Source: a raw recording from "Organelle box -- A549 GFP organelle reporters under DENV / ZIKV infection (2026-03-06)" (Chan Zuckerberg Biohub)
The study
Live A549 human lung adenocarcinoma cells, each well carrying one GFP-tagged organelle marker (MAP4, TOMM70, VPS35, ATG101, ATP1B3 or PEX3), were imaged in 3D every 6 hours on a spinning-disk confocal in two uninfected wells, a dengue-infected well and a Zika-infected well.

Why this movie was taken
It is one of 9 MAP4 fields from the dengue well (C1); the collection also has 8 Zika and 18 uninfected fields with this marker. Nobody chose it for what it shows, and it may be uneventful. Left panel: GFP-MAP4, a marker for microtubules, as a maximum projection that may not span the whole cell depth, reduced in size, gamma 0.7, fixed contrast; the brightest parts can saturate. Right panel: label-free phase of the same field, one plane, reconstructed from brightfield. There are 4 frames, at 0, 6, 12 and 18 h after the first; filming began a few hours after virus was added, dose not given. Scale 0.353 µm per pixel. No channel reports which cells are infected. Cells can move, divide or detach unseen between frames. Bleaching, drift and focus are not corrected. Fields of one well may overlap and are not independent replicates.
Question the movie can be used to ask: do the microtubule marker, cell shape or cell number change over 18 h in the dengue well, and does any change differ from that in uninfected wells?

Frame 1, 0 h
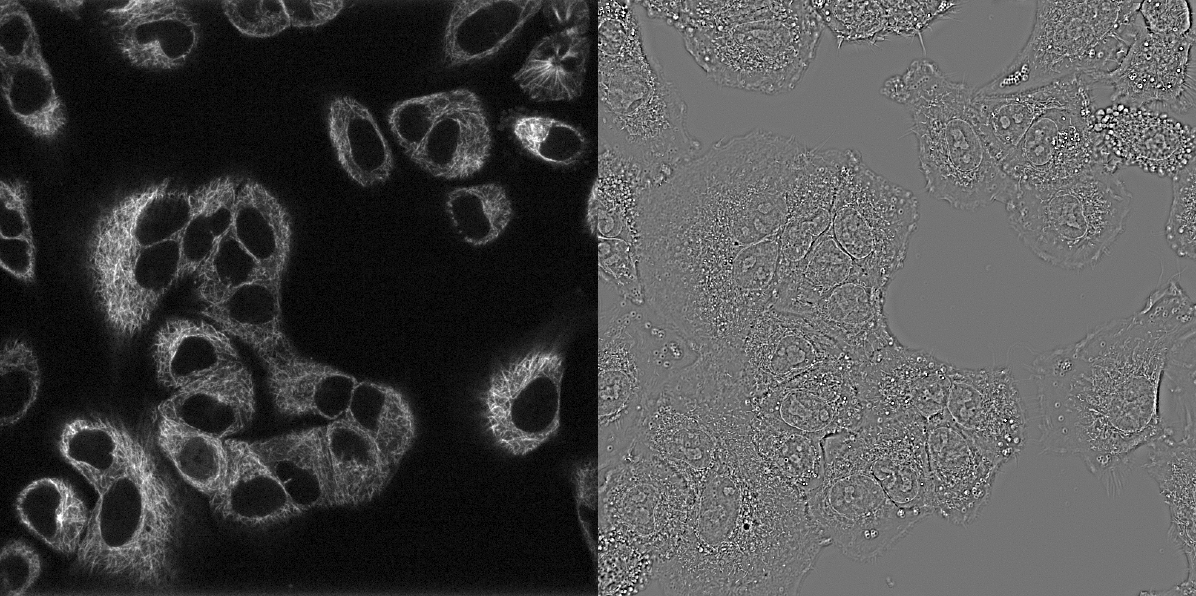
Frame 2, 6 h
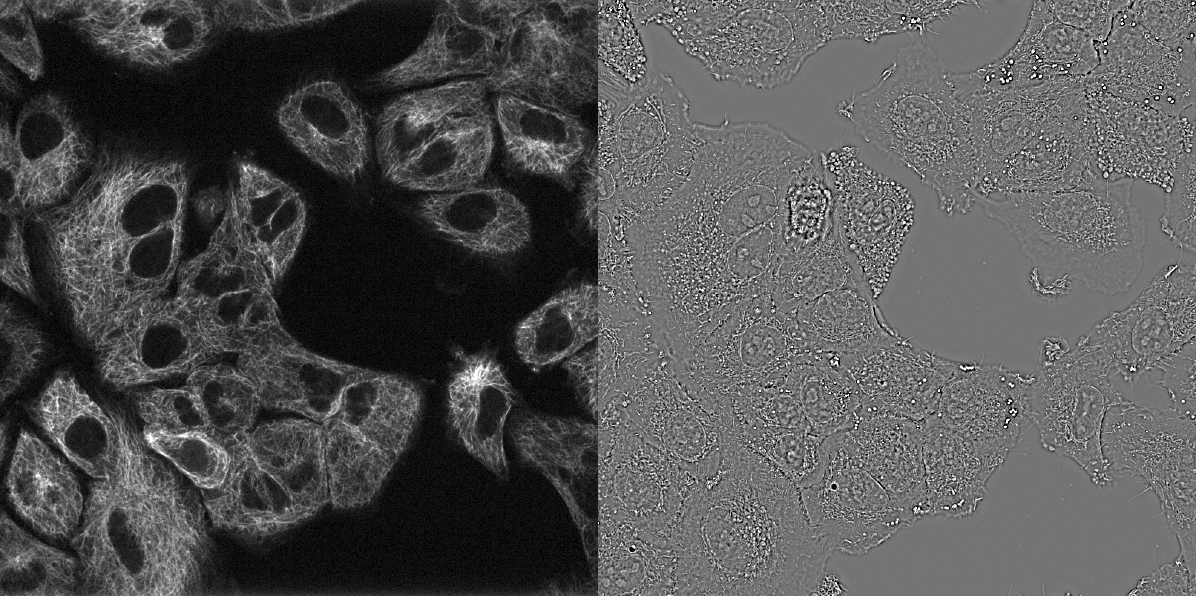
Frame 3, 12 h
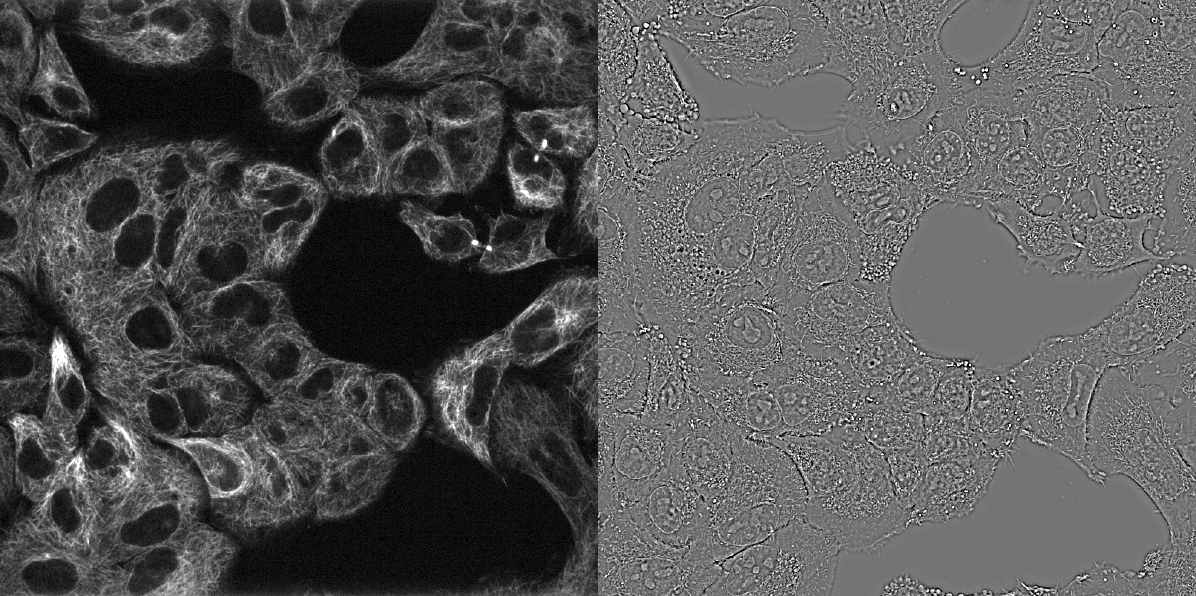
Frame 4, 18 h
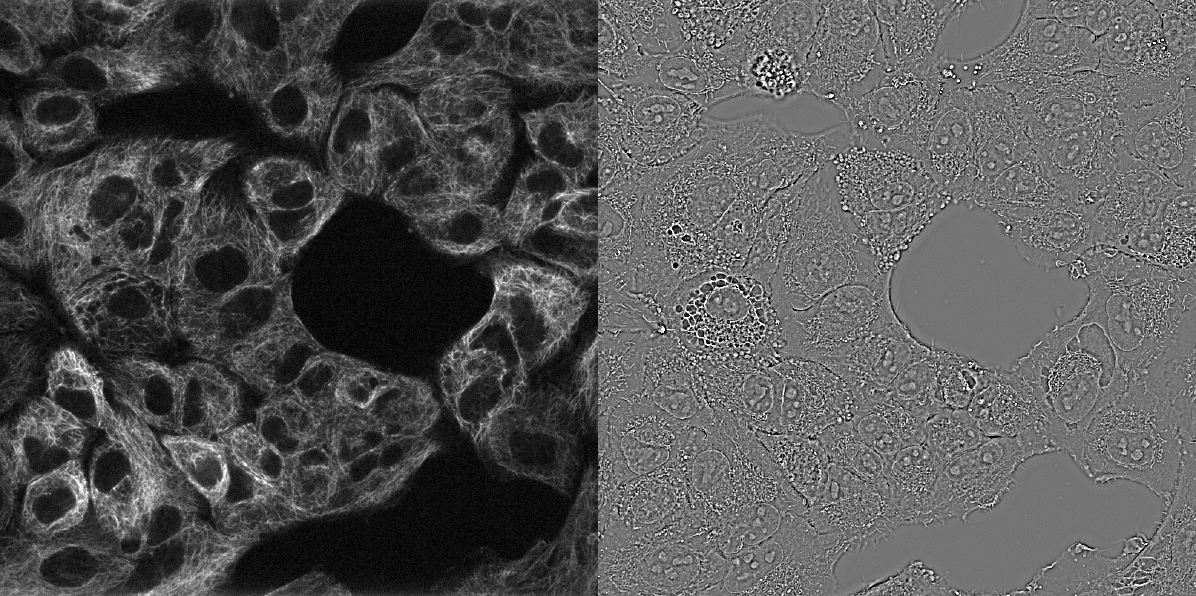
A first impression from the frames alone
One flat cell becomes a honeycomb of vacuoles within 6 h while keeping its attachment and nucleus. At 12 h this cell has a dense filament network and finely granular cytoplasm. At 18 h phase shows round compartments packed around the nucleus, and MAP4 is drawn into thin curved strands between voids. MAP4 is also sparser below the nucleus, and the nuclear shadow looks smaller than at 12 h. The cell has not rounded or detached, so this does not look like ordinary apoptosis. ER-derived vacuolation of the paraptosis-like kind known from Zika infection, swollen endolysosomes or macropinosomes could all do it. Three uninfected fields lacked such a cell and another dengue-well field had one. That makes infection plausible, but one cell here with no infection marker cannot show it.

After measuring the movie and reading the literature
A flat cell fills with vacuoles in six hours
In a dengue-exposed well, one flat lung cancer cell filled with dozens of bubble-like compartments between 12 and 18 hours, squeezing its microtubules into thin strands; one similar cell appears in a second dengue field and none in three uninfected fields, but nothing shows that either cell was infected.

What cannot be tested here comes first: no channel reports virus, ER or endosomes, the dengue condition is one well, and filming stops at the frame in which the vacuoles appear. Cause, membrane of origin and fate are therefore untested.

What is seen is one cell changing. Between 12 and 18 h a flat cell in the main island turns from finely granular into a honeycomb of dark, bright-walled compartments, larger at the edge and finer below the nucleus. MAP4, a separate channel, shows matching voids in 13 of 14 measured vacuoles, at about half the signal of their surroundings, with filaments confined to thin strands. MAP4 below the nucleus drops 60% while the field median drops 9%; the nuclear shadow also shrinks, by an uncertain amount. The cell stays flat with visible nucleoli; that it is dying, or not apoptotic, is not shown.

Could the display make this? A maximum projection can fill holes but not create them, so the MAP4 voids are real within the depth projected. It may not span the whole cell, so part of the MAP4 loss below the nucleus could be a change of height. Phase is one plane, so honeycombs at other heights could be missed in the other fields, weakening the negatives. Six-hour sampling limits onset to under 6 h.

Repetition is thin. The binucleate neighbour has a few vacuoles. One cell in DENV_7 at 18 h is packed with larger, irregular vacuoles, and its MAP4 is mostly at the margin; nearby voids may be gaps between cells. By eye, unblinded, 2 of 2 dengue fields, 0 of 3 uninfected and 0 of 1 Zika field contain such a cell. The first comparison gives p = 0.10, and the fields are not independent. The detector supports the index cell strongly (cluster of 12) but DENV_7 weakly (5, background up to 3). Total counts go against a dengue-specific effect: ZIKV_6 has 23 at 18 h and DENV_6 22.

Infection-associated vacuolation is my leading reading at about 50%, sporadic degeneration 38%, a well effect 10%.

The record reports nothing of this and has no paper. The nearest work opened is a review of ER-derived vacuolation and paraptosis-like death in Zika infection; dengue is linked to vacuoles in monocytes and glioblastoma cells. The primary Zika paper could not be opened. What remains as new is small: the under-6-h onset and the displacement of MAP4 in a live A549 cell. Blind scoring of all 35 MAP4 fields, then viral antigen and ER staining, would settle it.

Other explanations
1. Sporadic non-viral vacuolation or degeneration (endolysosomes, macropinosomes; drug-induced methuosis is described in A549, PMC9267113 abstract): about 38%. For: rare, one well, no infection marker; isolated dark vacuoles also occur before 18 h in this field and in a control. Against: no clustered case in three uninfected fields, which are sparser and cannot exclude a low rate. 2. Well or medium effect in C1 (osmotic, light, crowding): about 10%. For: only one dengue well exists. Against: most cells nearby look normal. 3. Lipid droplets: about 1%; small droplet-like granules in the same field look bright, these lumens dark with bright walls, though phase sign varies with focus. 4. Focus, reconstruction or mistaken identity: about 1%; voids match in GFP.

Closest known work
Nearest opened: PMC6971992, a review reporting time-lapse and EM evidence of extensive ER-derived vacuoles and paraptosis-like death in Zika-infected cells; same look, different virus, infection established, no mention of MAP4 in the passages read. Its primary source, PMC5470047, was tried but is not in the open collection. PMC7508361 (opened): Zika-infected myoblasts, vacuolation at 48 h; different virus and cell. PMC8121593 (opened): dengue exposure, vacuolated monocytes 82.5% against 24.1% in mock at 24 h; same virus, different cell; mock cells also vacuolate. PMC10476378 (opened): dengue 3 vacuolates U251 cells by EM, read there as apoptosis. PMC11496782 (opened): label-free phase of Japanese encephalitis virus in Vero, dark oval structures taken as convoluted membranes; different structure. PMC13288479 (opened): Zika and West Nile aggresomes in A549; the search of its text for vacuol- found nothing. PMC9267113 (not opened): drug-induced methuosis in A549. Left as new, if real: onset within 6 h and MAP4 exclusion in a live A549 cell of a dengue well.

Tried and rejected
Simple dark-blob count: did not discriminate; ZIKV_6 gave 251 at 18 h, DENV_7 62, DENV_6 56, and uninfected un2_7 gave 59 at 6 h. Rimmed-lumen totals: 22 (DENV_6), 11 (DENV_7), 23 (ZIKV_6), 7, 3, 3 (uninfected) at 18 h; only clustering singles out DENV_6 (12). DENV_7 at 5 is little above the background maximum of 3 seen in earlier dengue frames and ZIKV_6 (controls at most 2), so its case rests mainly on the eye; large irregular voids are excluded by the shape filter. Bright-network hole count failed even on the index cell. Smoothed phase SD peaked near, not on, the honeycomb cell, was almost equal in ZIKV_6 (28.3, 27.9) and missed DENV_7. MAP4 at the DENV_7 cell, 0.121 against 0.244 at the same pixels at 12 h, is not a tracked change because cells moved. No blind scoring and no per-cell denominators.

